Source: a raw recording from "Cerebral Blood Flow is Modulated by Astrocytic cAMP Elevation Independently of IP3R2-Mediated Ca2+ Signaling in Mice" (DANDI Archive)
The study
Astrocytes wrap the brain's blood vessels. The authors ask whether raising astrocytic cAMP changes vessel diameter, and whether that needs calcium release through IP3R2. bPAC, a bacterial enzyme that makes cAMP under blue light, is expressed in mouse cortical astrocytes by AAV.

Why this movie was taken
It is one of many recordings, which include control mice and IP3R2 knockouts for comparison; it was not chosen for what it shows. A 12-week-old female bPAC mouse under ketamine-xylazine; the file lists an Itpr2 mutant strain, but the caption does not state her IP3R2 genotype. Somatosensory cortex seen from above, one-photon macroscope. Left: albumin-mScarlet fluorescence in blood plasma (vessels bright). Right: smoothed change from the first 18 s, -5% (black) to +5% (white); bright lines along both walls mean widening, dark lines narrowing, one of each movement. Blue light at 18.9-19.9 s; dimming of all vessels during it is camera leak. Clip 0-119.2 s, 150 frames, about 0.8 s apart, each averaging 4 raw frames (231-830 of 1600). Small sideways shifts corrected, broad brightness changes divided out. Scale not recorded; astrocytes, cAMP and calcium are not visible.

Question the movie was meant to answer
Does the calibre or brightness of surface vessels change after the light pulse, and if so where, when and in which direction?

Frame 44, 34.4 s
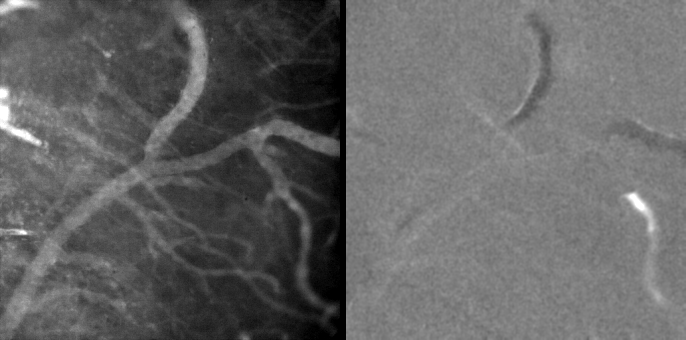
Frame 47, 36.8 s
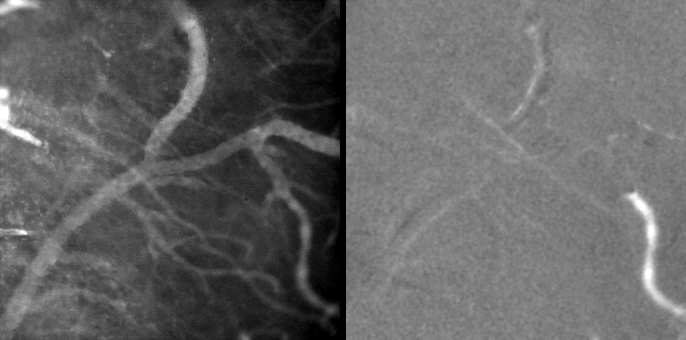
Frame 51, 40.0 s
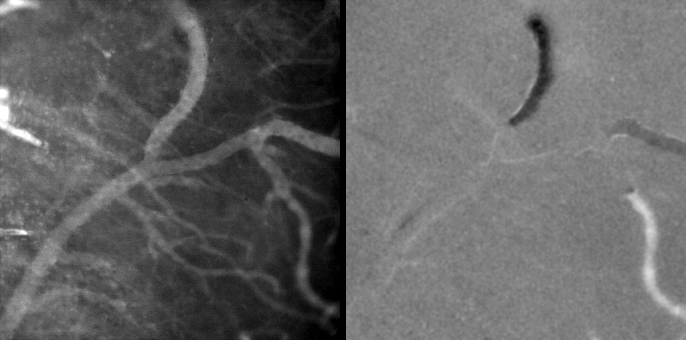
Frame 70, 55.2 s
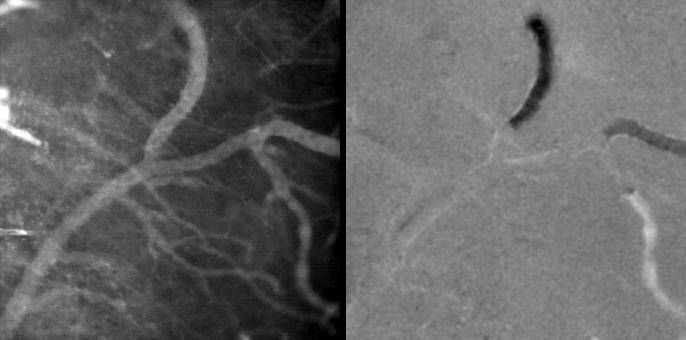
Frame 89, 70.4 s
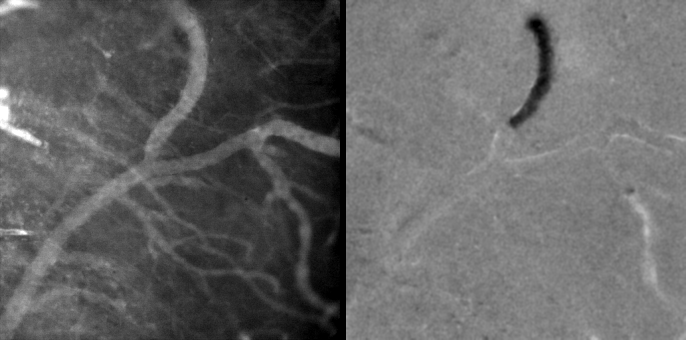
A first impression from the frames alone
A diffuse patch of cortex with no resolved vessel brightens after the light and slowly fades. Seen: a soft pale haze appears beside the upper limb by about 30-34 s, is clear from about 44 to 70 s and is fainter by about 85 s; it is absent in the sheet frames before the light. The notes do not mention it. It is present at 36.8 s, when the upper limb has recovered and is partly bright, so it is not simply a compensating halo of the dark lumen. It also lies on one side of the limb only. Inference: plasma volume in unresolved capillaries or intracortical arterioles may have risen locally, which is where astrocyte endfeet actually contact vessels. A focal region of bPAC expression would give such a patch. Alternatives are residual uneven illumination, imperfect removal of broad brightness changes, focus change or scattered light.

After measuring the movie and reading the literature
A glowing patch that spreads, starting before light
Beside one surface vessel of one mouse brain, a small patch slowly brightens by under 1% and then spreads outward while its centre fades, but it was already growing in the 19 seconds before the light pulse, so the light did not start it.

This is one event in one of six movies, seen only in data already corrected for broad brightness; raw frames, earlier frames and a repeat of this field were unavailable.

The hazy patch beside the upper vessel is real, but the light did not start it. It begins as a small spot on the vessel's outer side and reaches nearly 0.8% above baseline about a minute in. None of 265 placebo boxes in the same movie gets there. The neighbouring limb flickers and dims, and the correction turns that into a faint halo on both sides. Once that is regressed out the inner side goes flat and the patch stays. Passing the real vessel signals through an emulated correction, with no patch, made at most 0.05%.

The timing breaks the proposed link to astrocytic cAMP. The patch climbs at 0.016% per second before the pulse and at the same rate after it, with fitted onset at the clip start. Without halo regression the later slope is a little lower, 0.012. A branch in the same movie is flat before the pulse and rises mainly from about nine seconds afterwards, so the test can see a delayed onset. A light effect added later to a growing patch cannot be excluded.

The patch also spreads. Its fitted width triples, and squared width grows almost linearly. The centre peaks at 56 s and then drops to 40% of its mid-clip level, while the ring at 30-40 pixels is still 21% above its own. Stationary blobs do not do this, whether inserted after correction or passed through an emulated one. So 'fades' is half the story: the centre fades while the surroundings fill.

Labelled plasma escaping near the vessel would look like this, but the cause is untested. No leak site is visible, the outer rings are faint and the spread is weaker to the south-east. A spontaneous blood-volume change that recruits neighbouring vessels, or a slow optical artefact on the thinned skull, remains possible. Against uniqueness, 3 of 721 discs in the five other movies also grow before the light, though ring tests at or near them show no orderly outward spread.

The source paper could not be found in the open library and its record mentions no such patch. The nearest paper opened, on the tracer itself (PMC9606131), uses it for barrier permeability; what would be new is a single unprovoked spreading patch. Its practical value is a caution that a patch which looks light-evoked in difference images may have started earlier.

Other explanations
1) Light-evoked plasma volume rise in unresolved vessels (first reader): about 5% as a cause of the onset. Against: growth precedes light at the same rate. It could still add to the later growth; not separable here.
2) Spontaneous local blood-volume change or deep vessel, independent of light: about 30%. For: vessels here fluctuate before light and similar early growth occurs in 3 of 721 discs elsewhere. Against: a fixed source should rise and fall together; a spreading recruitment of vessels would escape this test.
3) Halo from the brightness correction: about 5% for the core, though part of the wide glow is halo (high-pass patch-limb r=-0.59). Against: with real vessel traces and no patch, emulated correction left at most 0.05% and no pre-light growth; the core grows while the limb is bright at 24 s. The true correction is unknown, so this is an emulation.
4) Slow optical artefact (moisture or debris on the skull, focus drift, bleaching): about 20%. For: small, depth unknown, soft patches of both signs in other movies including controls. Against: orderly outward growth from a point.

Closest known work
Nearest opened: PMC9606131 (passages). Liver-secreted albumin-mScarlet plasma label, wide-field cortical imaging, barrier permeability tested after inflammation. Same tracer and similar macroscope; the passages read describe no focal spreading patch. Left as new: one unprovoked spreading patch, if it is plasma.
PMC10487464 (passages opened): same tracer through thinned skull with optogenetic astrocyte Gq stimulation, no noticeable arteriole diameter change. Differs in pathway, awake state and readout (vessel diameter).
PMC5578736 (not opened; search abstract): fluorescent dextrans spread diffusively in brain parenchyma after deliberate injection.
PMC5975718 (not opened; search abstract): albumin extravasation after status epilepticus by MRI, injury-driven and over days.

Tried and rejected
Light-locked onset: rejected by pre-light slope and broken-stick fit, repeated on the left panel and without the first 3 frames.
Correction halo for the core: rejected by regression and concave mirror and by emulated correction with Gaussian widths 20, 35 and 60 px.
Stationary source: rejected by inserted blobs. After correction, their rings peak at 55-59 s apart from one outermost ring with almost no signal. Through the emulated correction they peak at 53-61 s, apart from one outermost ring at 68 s and one with no signal, and late/peak ratios stay 0.38-0.55 against 0.38 to 0.96 in the real plume.
A difference-of-Gaussian search gave a NEGATIVE pre-light slope at the patch (-0.0029) because the fluctuating limb lies in its surround; not used for timing, though it ranks the patch highest of 1507 tissue points at 52-64 s.
Cross-movie disc test: 2 discs in the main movie, both on the patch, and 3 of 721 elsewhere pass; vessel halos were not regressed out in the other movies.
Diffusion coefficient not computed: scale unrecorded.

